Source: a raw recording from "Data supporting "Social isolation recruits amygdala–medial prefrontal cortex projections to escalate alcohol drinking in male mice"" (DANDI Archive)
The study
The authors image neurons of the basolateral amygdala or medial prefrontal cortex in male mice with a head-mounted miniscope through a GRIN lens, before or during social isolation, and ask how isolation and the amygdala-prefrontal pathway affect alcohol drinking and neural responses to alcohol and social contact.

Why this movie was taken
It is one trial (6 of 30) of a cued 15% alcohol versus water session, before isolation, in freely moving mouse Cohort13b-M1-1. Prelimbic neurons express GCaMP7f, brighter when a neuron is active. Left panel: background-filtered fluorescence, grey, fixed contrast. Right panel: each pixel minus its 25th percentile in the clip, so brighter means above that baseline; not dF/F. The clip runs 0 to 59.7 s in 200 frames, about 0.3 s apart, each averaging 3 raw frames. A cue light at 9.8 s signals about a minute of access to both bottles, so the clip may end before access does. Amygdala axon terminals are stimulated optogenetically in this trial, but light times are not stored. No licks are recorded. The scale is unknown, motion and bleaching are uncorrected, and the view may be rotated or mirrored.

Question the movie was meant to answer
Does prelimbic activity change during a cued drinking trial with amygdala terminal stimulation, and if so where and when?

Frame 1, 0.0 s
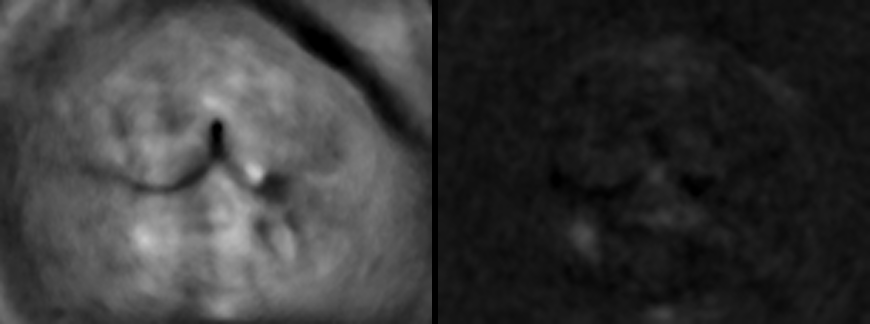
Prelimbic pyramidal neurons and interneurons sit here in a living cortex crossed by blood vessels, which absorb light and so appear as a dark, forked branch through the middle of the field and a thicker trunk at its edge. When a neuron fires, calcium enters through voltage-gated channels and binds GCaMP7f, which brightens within a fraction of a second and fades over roughly a second or less after a brief burst. At about 0.3 s per frame, the movie follows bursts and sustained firing rather than single spikes. Basolateral amygdala axons, known from other work to be glutamatergic, excite prelimbic pyramidal cells and also recruit interneurons, so stimulating their terminals could raise or suppress local activity. The trial asks which happens once the cue offers alcohol and water.

Now, nearly ten seconds before the cue, the network is mostly near its baseline. One soft patch beside the curved vessel arm is modestly above it, and a fainter band lies below the fork, probably a few active cells blurred by out-of-focus neuropil. The bright spots in the filtered view that do not stand out above baseline more likely reflect steady indicator or tissue brightness than current firing. The dark vessel edges in the baseline-subtracted view could come from slight brain motion or blood-volume change, so they are not evidence of neuronal inhibition.

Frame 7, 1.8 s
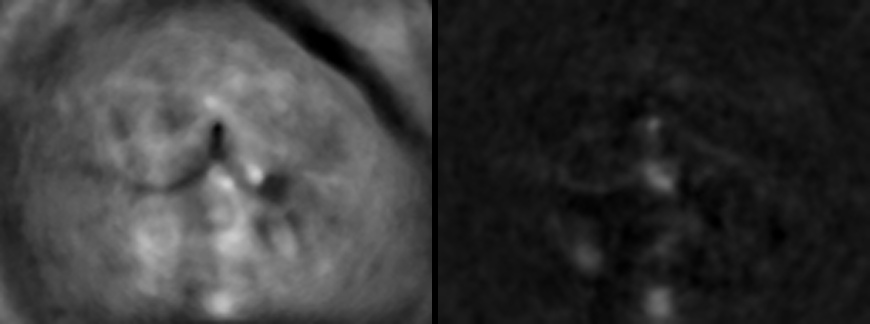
A small group of prelimbic neurons becomes active eight seconds before the cue, so this is ongoing activity rather than a response to it. In the crotch of the vessel fork, GCaMP7f signal climbs within about 0.6 s and then holds to 1.8 s. A single brief burst would probably have begun to fade, so sustained or repeated firing by one or a few blurred cells is more likely. A second site, at the edge of the view below the fork, rises later, mostly after 1.2 s. The staggered onsets suggest separate cells or small groups rather than one common drive, and most of the field stays near baseline.

Beside the curved arm, the first patch fades by 1.2 s and a similar one appears slightly farther from the vessel at 1.5 s, probably a neighbouring cell, because the step is many times larger than any sideways shift of the tissue. The vessel stem and arm turn from dark to faintly bright together along their whole length, which fits a change in blood volume or focus better than neuronal activity.

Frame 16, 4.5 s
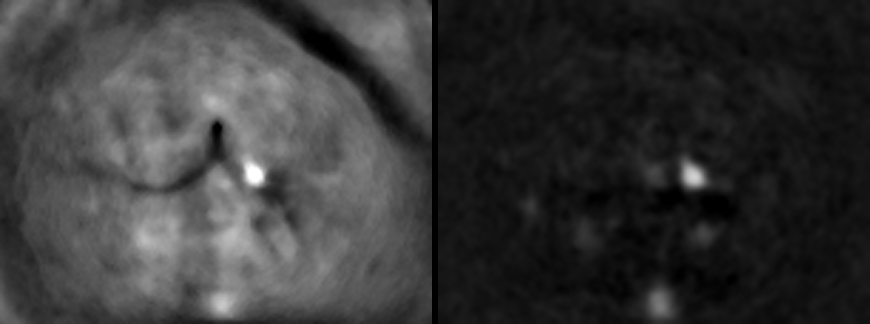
One prelimbic neuron fires strongly about five seconds before the cue. Just off the vessel fork, beside the shorter arm, its GCaMP7f signal jumps between 4.2 and 4.5 s, after staying near baseline. So fast and large a rise in a compact, soma-like spot probably reflects a burst of spikes. The spot was already visible in the filtered view, so this cell's resting indicator brightness had marked it before it became active.

The neighbouring activity in the crotch of the fork declines gradually from 1.8 to 4.5 s, slower than decay after a single brief burst, so firing there probably tapered off. The site at the edge of the view stays elevated throughout, suggesting continued firing. These independent time courses favour sparse ongoing activity over a shared drive, although unrecorded stimulation times leave the burst's trigger open. The dark areas around the bursting cell could come from tissue motion or background filtering, so they do not establish inhibition.

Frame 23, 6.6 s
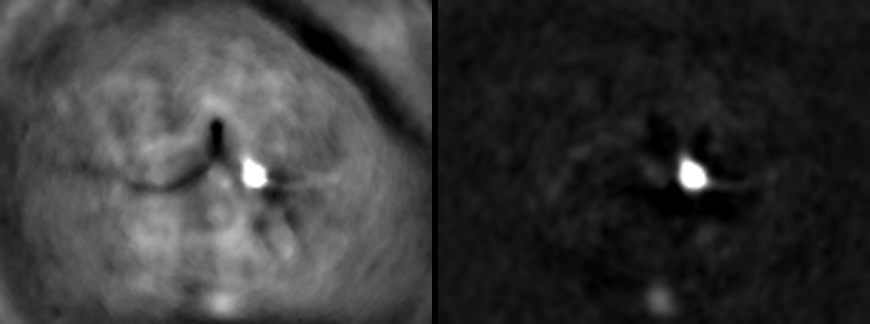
The same prelimbic neuron beside the vessel fork fires a second, stronger burst about three seconds before the cue. Its GCaMP7f signal falls to about a third over 1.5 s, by 6.0 s, then climbs in two steps to saturate the display at 6.6 s, so the true peak is hidden. The stepwise rise suggests spikes accumulating over at least 0.3 s, with calcium entering faster than it is cleared. A thin line now runs from the soma alongside the shorter vessel arm, a fainter version of one that accompanied the 4.5 s burst. Because it brightens with the soma and not with the vessel, it is probably a dendrite filled by calcium as spikes propagate back into it.

No comparable recruitment spreads to neighbours: the crotch site stays weakly active until 6.3 s, and the site at the edge of the view slowly dims. The dark surround weakens as this cell fades and deepens as it bursts, favouring background filtering over inhibition. That could also account for the crotch site's dimming at 6.6 s.

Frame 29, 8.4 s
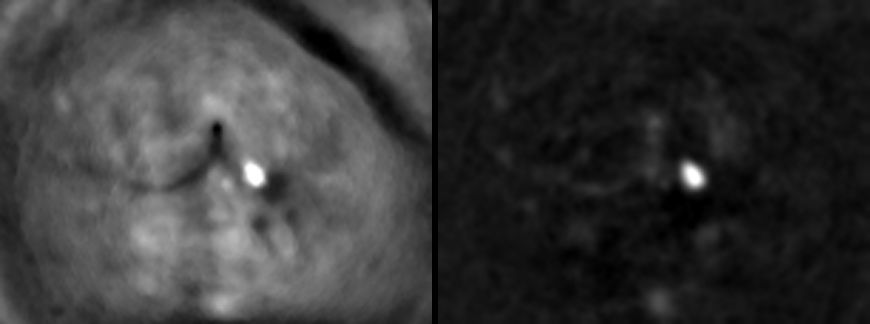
The bursting prelimbic neuron is now clearing calcium, but slowly. Its GCaMP7f signal still reaches display saturation 1.8 s after the burst, although the saturated core shrinks steadily, whereas its first burst had fallen to about a third in 1.5 s. A larger calcium load probably explains part of this, and clipping hides the early decline. Some continued firing could also slow the fall, but no new rise is visible. The thin process beside it fades by about 7.2 s, well before the soma. Faster clearance fits a thin dendrite with a high surface-to-volume ratio.

Other activity stays weak. A patch below this neuron is modestly elevated from 7.2 to 8.4 s, but it also appeared with the cell's earlier bursts and lies just outside the dark surround, so background filtering may create part of it. Another patch farther below the curved vessel arm brightens briefly at 7.2 to 7.5 s, probably sparse firing in a separate cell. The vessel stem and arm brighten together at 8.4 s, which better fits blood volume or focus. The dark surround weakens as the neuron dims, again arguing against inhibition.

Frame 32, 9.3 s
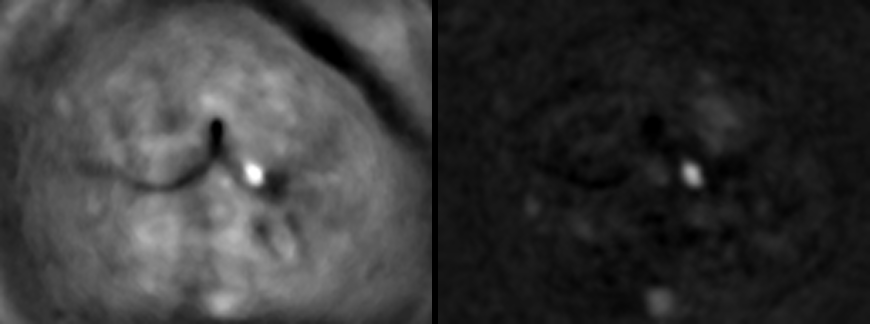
The bursting prelimbic neuron keeps clearing calcium, with no new burst before the cue. Its GCaMP7f signal now drops below the display limit, so its fall can be followed: it dims smoothly from 8.7 to 9.3 s with no step back up. The decline is still slow nearly three seconds after the burst, which suggests buffered calcium being pumped out gradually, perhaps with some low-rate firing that this frame rate cannot resolve. Because the soma remains well above baseline half a second before the cue, any later signal must be judged against this residual decay.

A broad, dim patch between this neuron and the thick vessel trunk persists and spreads slightly. Its soft edges suggest out-of-focus cells or neuropil, possibly weakly active. The patch below the neuron disappears at 8.7 s in the same frame as the dark surround, so it was probably in large part a by-product of filtering around the bright soma. The site at the edge of the view also stays modestly elevated, so its earlier dimming did not end in silence. The fork stem and curved arm switch from bright to dark together, favouring blood-volume or focus change over neuronal activity.

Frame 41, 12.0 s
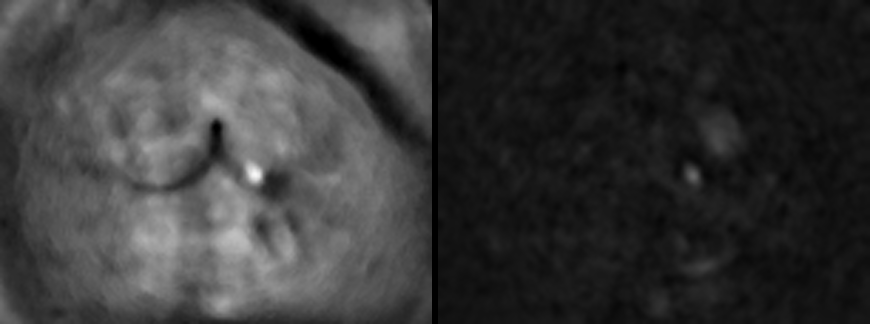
The prelimbic cells show no large cue response in the first 2.2 s after it: most of the field stays near baseline, and the cell that burst earlier keeps clearing calcium. Its GCaMP7f signal pauses for one frame at cue onset and then falls on, a wobble far smaller than any of its bursts, so neither the cue nor any amygdala terminal stimulation in this window evokes a detectable new burst in it. The glow that remains is best read as the tail of its pre-cue burst, perhaps with some low-rate firing. Background filtering removes diffuse changes, so a uniform rise across the neuropil would not show.

The broad patch between this neuron and the vessel trunk sinks to about half by 10.8 s, then more than doubles to its strongest level so far at 11.7 s, nearly 2 s after the cue. It stays bright while the vessels change, so renewed firing in out-of-focus cells or neuropil is likely. Because it was active before the cue, this need not be cue-driven. The site at the edge of the view fades toward baseline, and a faint arc appears near it at 12.0 s, too brief to interpret yet.

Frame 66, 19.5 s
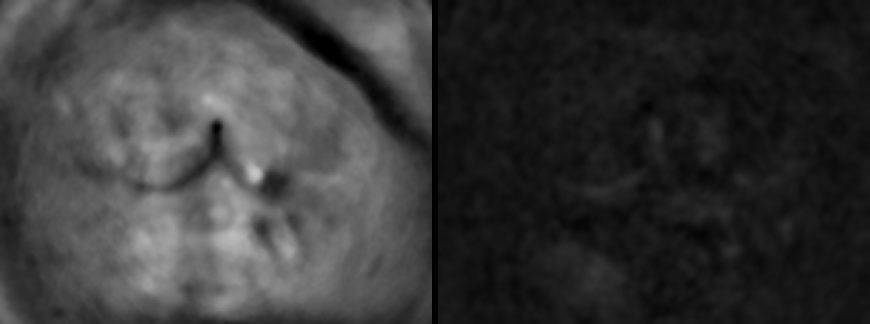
The prelimbic network shows only brief, local activity from 2 to 10 s after the cue, then settles near baseline. The neuron that burst before the cue finishes clearing its calcium: its GCaMP7f signal declines steadily, apart from a small upward step at 12.3 s, and is almost gone by 15 s, with no visible new burst. It stays bright in the filtered view, as expected from its resting indicator brightness.

Between the vessel stem and the broad patch, a new group of one or a few blurred cells activates abruptly at 12.6 to 12.9 s, peaks near 14.4 s, holds to about 15.9 s and fades by 17.1 s, suggesting about three seconds of repeated firing. The broad patch weakens first, then nearly regains its earlier level by 16.8 s as the new group fades, so the two are probably separate sources. Another small site, just inside the edge of the view, is active around 14.4 s. These signals could reflect the cue, behaviour, stimulation or ongoing firing. Any stimulation in this window has not caused visible widespread recruitment of cells. The faint lines along the vessel at 19.5 s better fit blood volume or focus.

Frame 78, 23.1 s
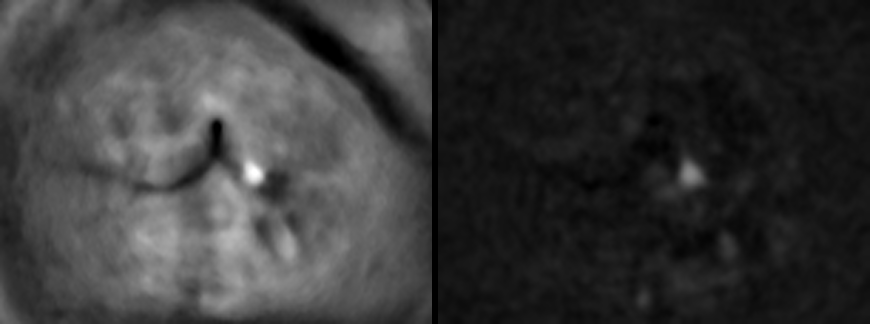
The same prelimbic neuron beside the shorter vessel arm fires again about 13 s after the cue, having returned to baseline first, so this is a new burst and not leftover calcium. Its GCaMP7f signal is flat at 22.5 s and strong by 23.1 s, still below the display limit it reached before the cue; the burst may be smaller or still building. Because this cell also bursts before the cue, its firing now cannot be assigned to alcohol access or amygdala input.

Other cells lead it. A compact site farther below the shorter arm is active by 20.7 s and stays elevated through 23.1 s, suggesting sustained firing. The crotch of the fork reactivates at 21.9 to 22.5 s, then dims as the neighbour bursts, where background filtering may exaggerate the drop. A small spot near the edge of the view appears by 22.5 s. These staggered onsets could reflect loosely shared input, but most of the field stays near baseline.

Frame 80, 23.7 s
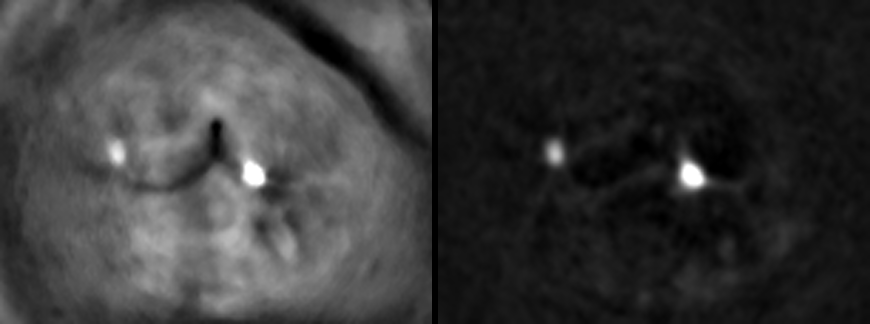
Two separated prelimbic neurons now fire strongly within less than a second of each other. The burster beside the shorter vessel arm was still building at 23.1 s: its GCaMP7f signal saturates the display by 23.4 s and stays there, so the earlier suggestion of a smaller burst no longer holds. A thin line extends sideways from its soma at 23.4 and 23.7 s, in the same place as the line that accompanied the 6.6 s burst, although the vessel stem is not bright now. This strongly favours a calcium-filled dendrite.

Near the far end of the curved arm, a second, compact neuron goes from baseline at 23.1 s to faint at 23.4 s and bright at 23.7 s, probably a spike burst. Its later onset could reflect shared input reaching cells with different excitability, or coincidence; the lag is much longer than a single synaptic delay. The crotch signal dims meanwhile, probably through filtering around the brighter soma, and the site farther below the shorter arm dims only slightly, so recruitment stays selective. The lines along the curved arm better fit blood volume or focus.

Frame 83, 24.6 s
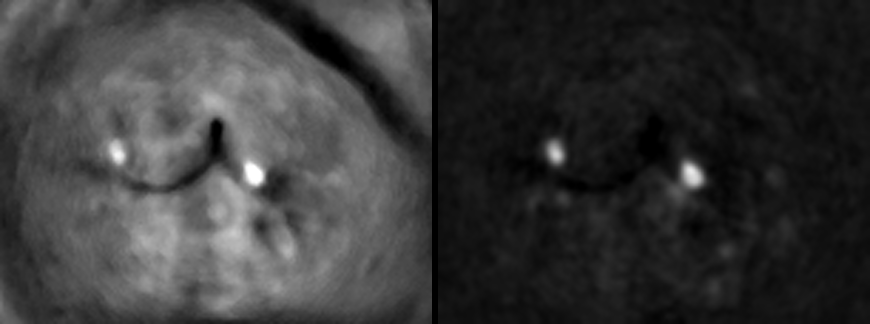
Both prelimbic neurons stop building calcium and begin clearing it, so this paired activation is short. The cell near the far end of the curved arm peaks at 24.0 s, about 0.6 s after its first faint rise, then dims through 24.6 s. The burster beside the shorter arm stays fully saturated until 24.0 s and falls below the display limit by 24.6 s, only about 1.2 s after reaching it. After the 6.6 s burst it was still clipped 1.8 s later, so this burst probably brought in less calcium or ended sooner.

The thin process fades by 24.3 s, ahead of the soma, as before. The vessel darkens over the same frames, but the process brightens only with this cell's bursts, so rapid clearance from a thin dendrite remains the better reading.

A faint glow on the burster's crotch side grows from 24.0 to 24.6 s, possibly a weakly active neighbour or a release from background filtering. No widespread recruitment follows the pair.

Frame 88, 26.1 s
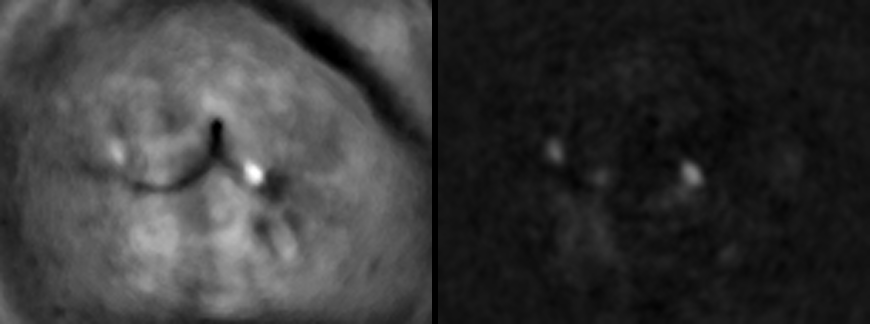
A third prelimbic neuron fires briefly while the first two clear their calcium, so activity passes among a few cells without spreading. On the curved vessel arm, between the pair, GCaMP7f signal goes from little above baseline at 24.9 s to its peak at 25.2 s, then fades steadily to about 40% by 26.1 s. The rise within about one frame and the loss of half in some 0.6 s fit a short burst. Vessel change explains it poorly, because only one compact, soft-edged spot brightens rather than the whole arm, probably a slightly out-of-focus cell. Its onset trails the pair by more than a second, too late for one brief synaptic volley to explain simply.

The pair dims with no new rise and at similar rates: from 24.6 to 26.1 s each falls to about 40 to 50% of its level, so the two cells clear comparable signals alike. The crotch-side glow weakens alongside the burster, so blurred light from that cell may contribute. A faint haze below the curved arm at 26.1 s is too brief to interpret.

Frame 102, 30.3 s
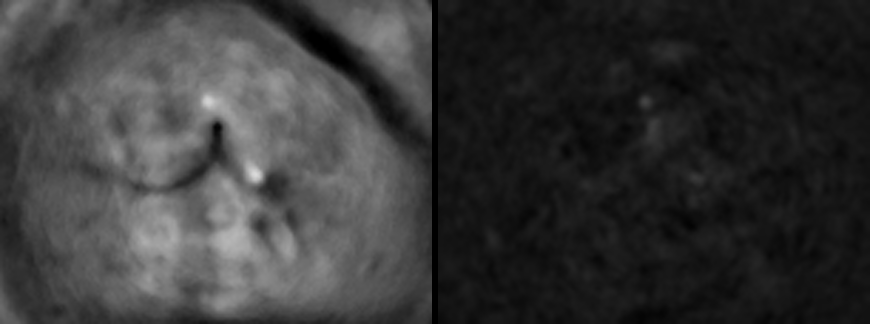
The paired prelimbic neurons finish clearing their calcium while weaker, more diffuse activity briefly appears below the vessels. The far-arm cell is almost at baseline by 28.8 s and the burster beside the shorter arm by about 30 s, both at roughly a tenth of their peaks, with no visible new burst in either.

The haze below the curved arm proves to be real activity: GCaMP7f signal there strengthens into a broad patch at 27.6 s, then fades by 28.8 s. Its soft edges suggest out-of-focus cells or neuropil firing together. The crotch-side glow holds, rounded, through 28.2 s while the burster dims, so blurred light from that cell no longer explains it well; a separate, weakly active source is more likely.

Beyond the tip of the vessel stem, a faint band appears by 28.2 s and lasts to 30.3 s, perhaps low-level firing. A compact spot closer to the tip climbs gradually from about 28.8 s to 30.3 s, probably a cell that has begun to fire weakly. The glow on the stem itself better fits blood volume or focus.

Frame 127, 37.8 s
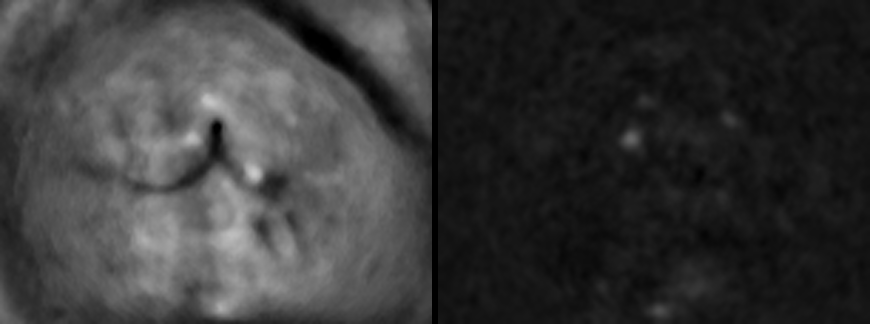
About 22 to 28 s after the cue, a different small set of prelimbic neurons takes over from the earlier pair, which shows no new burst. The stem-tip cell's weak signal falls to under half its 30.3 s level by 32.7 s and creeps up again from 33.0 s. It then more than doubles within one frame at 34.2 s, probably a burst on top of low-level firing. The stem and curved arm brighten at the same time, probably through blood volume or focus, but the cell stays bright at 35.4 s after they dim, which favours real firing.

A compact neuron between the stem and the thick trunk joins almost at once, clearly by 34.5 s. The site at the edge of the view below the fork rises from about 34.5 s and peaks near 36.3 s. Another cell, between the stem and curved arm, switches on at 36.0 s and is brightest at 37.8 s as the others dim. The first two onsets fall within 0.3 s and the rest follow within 2 s, which fits loosely shared input, behaviour or local circuitry. Without stimulation times, they cannot be assigned to amygdala drive, and most of the field remains near baseline.

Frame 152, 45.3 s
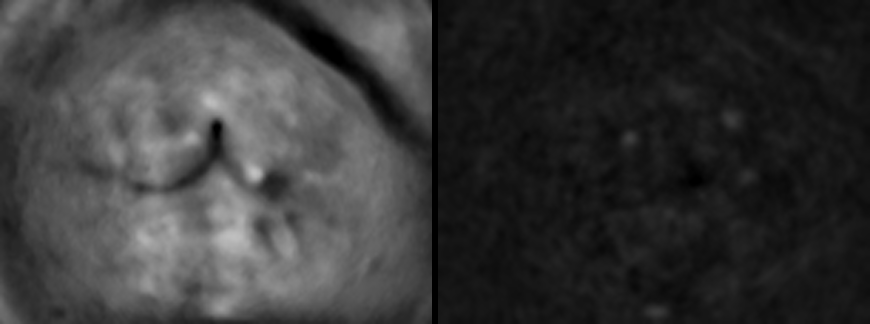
Four separated prelimbic sites strengthen within about a second of each other some 30 s after the cue, repeating the set active earlier but more tightly. The cell between the vessel stem and curved arm more than doubles between 39.3 and 39.6 s, the site at the edge of the view rises fourfold by 39.9 s, the neuron between the stem and thick trunk strengthens by 39.9 s, and the stem-tip cell joins at 40.5 to 40.8 s. The low point at 39.0 s is mostly the tail of their earlier activity, which had peaked at different times. None of the four follows the vessel's brightness changes, so renewed firing is the best explanation.

The stem-arm cell holds a high GCaMP7f signal until about 42 s, suggesting repeated spikes, then fades and is faint by 45.3 s. The stem-tip cell, edge site and trunk-side neuron have lost roughly a third to a half of their peaks by 42.9 s. Shared input with cell-specific firing duration would fit, but its source could be amygdala, behaviour or local circuitry. The earlier burster shows no new burst; the dark spot on its soma at 45.3 s is a dip of a size seen at other quiet moments, not evidence of inhibition.

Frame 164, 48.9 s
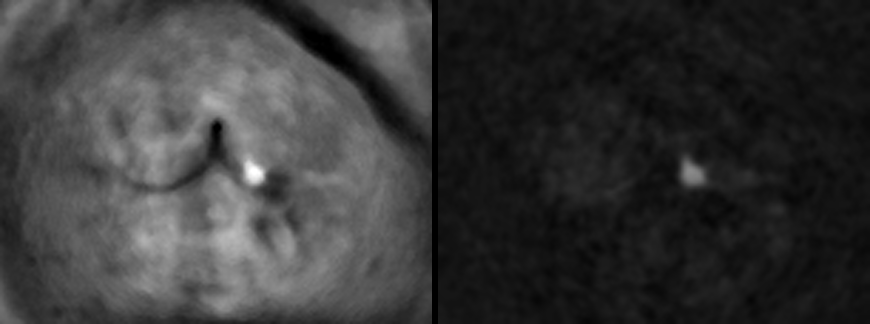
The prelimbic burster beside the shorter vessel arm fires again about 39 s after the cue, ending roughly 25 s without a visible new burst. Its GCaMP7f signal goes from no rise at 48.3 s to clearly bright at 48.6 s and strong by 48.9 s, too fast and too local for a vessel change, so this is probably a new spike burst. It is still below the display limit, and no clear dendrite-like line has appeared.

The earlier synchronous group falls silent first: the stem-arm cell and edge site are nearly gone by 47.1 s, and a spot beyond the stem tip appears only briefly around 45.6 to 45.9 s. A broad, faint haze inside the curved arm lasts from 46.5 to 48.3 s, perhaps neuropil activity or blood-volume change.

The soma's shallow dip at 45.3 s has recovered by about 47 s, before the burst, so it gives no sign of an inhibition released into firing. The burst's cause remains unresolved.

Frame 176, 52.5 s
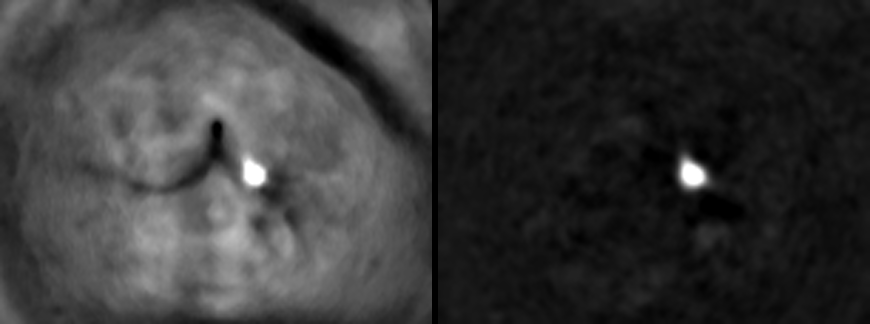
The prelimbic burster beside the shorter vessel arm fires a small burst, clears it, then fires a much larger one about 42 s after the cue. GCaMP7f signal from the 48.9 s burst halves by 49.5 s and is down to a fifth by 50.7 s, so that burst was brief and not the start of a longer build-up. The soma is still low at 51.3 s, jumps almost to the display limit within one frame at 51.6 s, slips back slightly at 52.2 s and saturates widely at 52.5 s. This suggests two closely spaced volleys of spikes, the second adding calcium before the first was cleared. A faint line beside the soma at 51.6 to 51.9 s fits the same dendrite as before.

The fast recovery from the small burst, against the slow tail after 6.6 s, supports clearance time growing with calcium load. A similar small-then-large sequence, with a stepwise second burst, occurred before the cue, so this may be the cell's usual firing pattern; neither alcohol access nor amygdala stimulation is needed to explain it.

No strong partner joins: faint patches below the cell come and go, and the vessel lines at 51.3 s fit blood volume or focus. The dark patch beside the soma at 52.5 s probably reflects background filtering, not inhibition.

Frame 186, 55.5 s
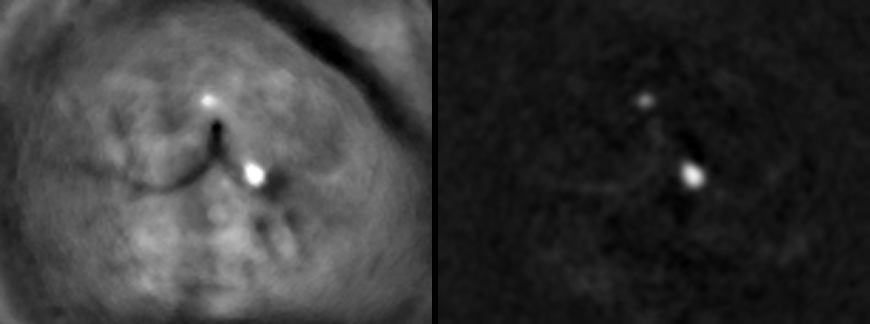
The burster beside the shorter vessel arm reaches its largest visible extent at 52.8 s, then stops gaining calcium and clears it slowly. Its GCaMP7f signal stays clipped for most of the interval, but the bright core shrinks steadily from 53.1 s and dips just below the display limit by 55.5 s, with no visible new rise. This repeats the slow tail after the 6.6 s burst, again pointing to a large calcium load, though low-rate firing could prolong it. The thin line leaves the soma again at 52.8 s, weakens at 53.1 s and is almost gone by 53.4 s. Its return in the same place with this burst makes a fast-clearing dendrite the likely explanation.

A second neuron, just beyond the vessel-stem tip, becomes active about 44 s after the cue: it is faint at 53.4 s, clear by 54.0 s, and holds through 55.5 s, suggesting repeated spikes. It stays bright as the stem beneath changes from dark to faintly bright, so a vessel change is unlikely to explain it. Its onset trails the burster's first jump at 51.6 s by nearly 2 s and its second at 52.5 s by about 0.9 s, so one brief shared volley fits poorly. A faint patch below the curved arm fades by 55.5 s, and no wider recruitment follows.

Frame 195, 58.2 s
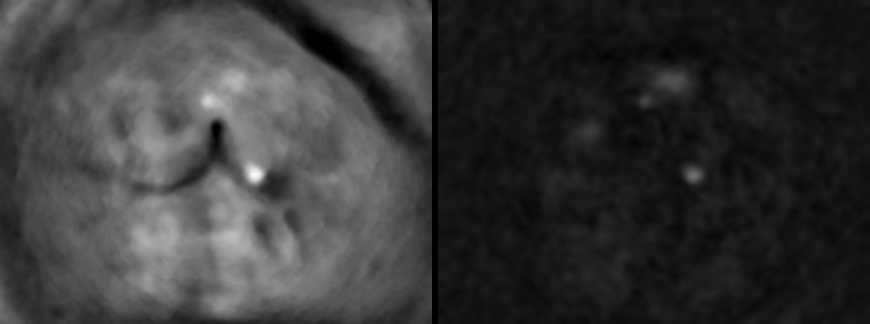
Activity shifts again about 48 s after the cue: two new, blurred prelimbic sources appear as the burster beside the shorter vessel arm continues to clear calcium. On the concave side of the curved arm, GCaMP7f signal rises at 57.6 s as an elongated patch and persists, rounder, at 58.2 s. A broader patch beyond the stem-tip cell, toward the thick trunk, joins by 58.2 s and also brightens the filtered view. The vessel glow had gone by 57.0 s, so a vessel change explains these rises poorly; out-of-focus cells or neuropil becoming active is more likely. Their close timing could reflect shared input, but the source is unknown.

The burster's signal drops fastest until about 57.0 s, changes little through 57.6 s, then dims further, still above baseline more than 5 s after its peak. Low-rate firing could prolong this tail, but no new burst is visible. The stem-tip cell holds until about 57.3 s, then weakens as its neighbour brightens, probably because its firing stops, although background filtering may exaggerate the drop.

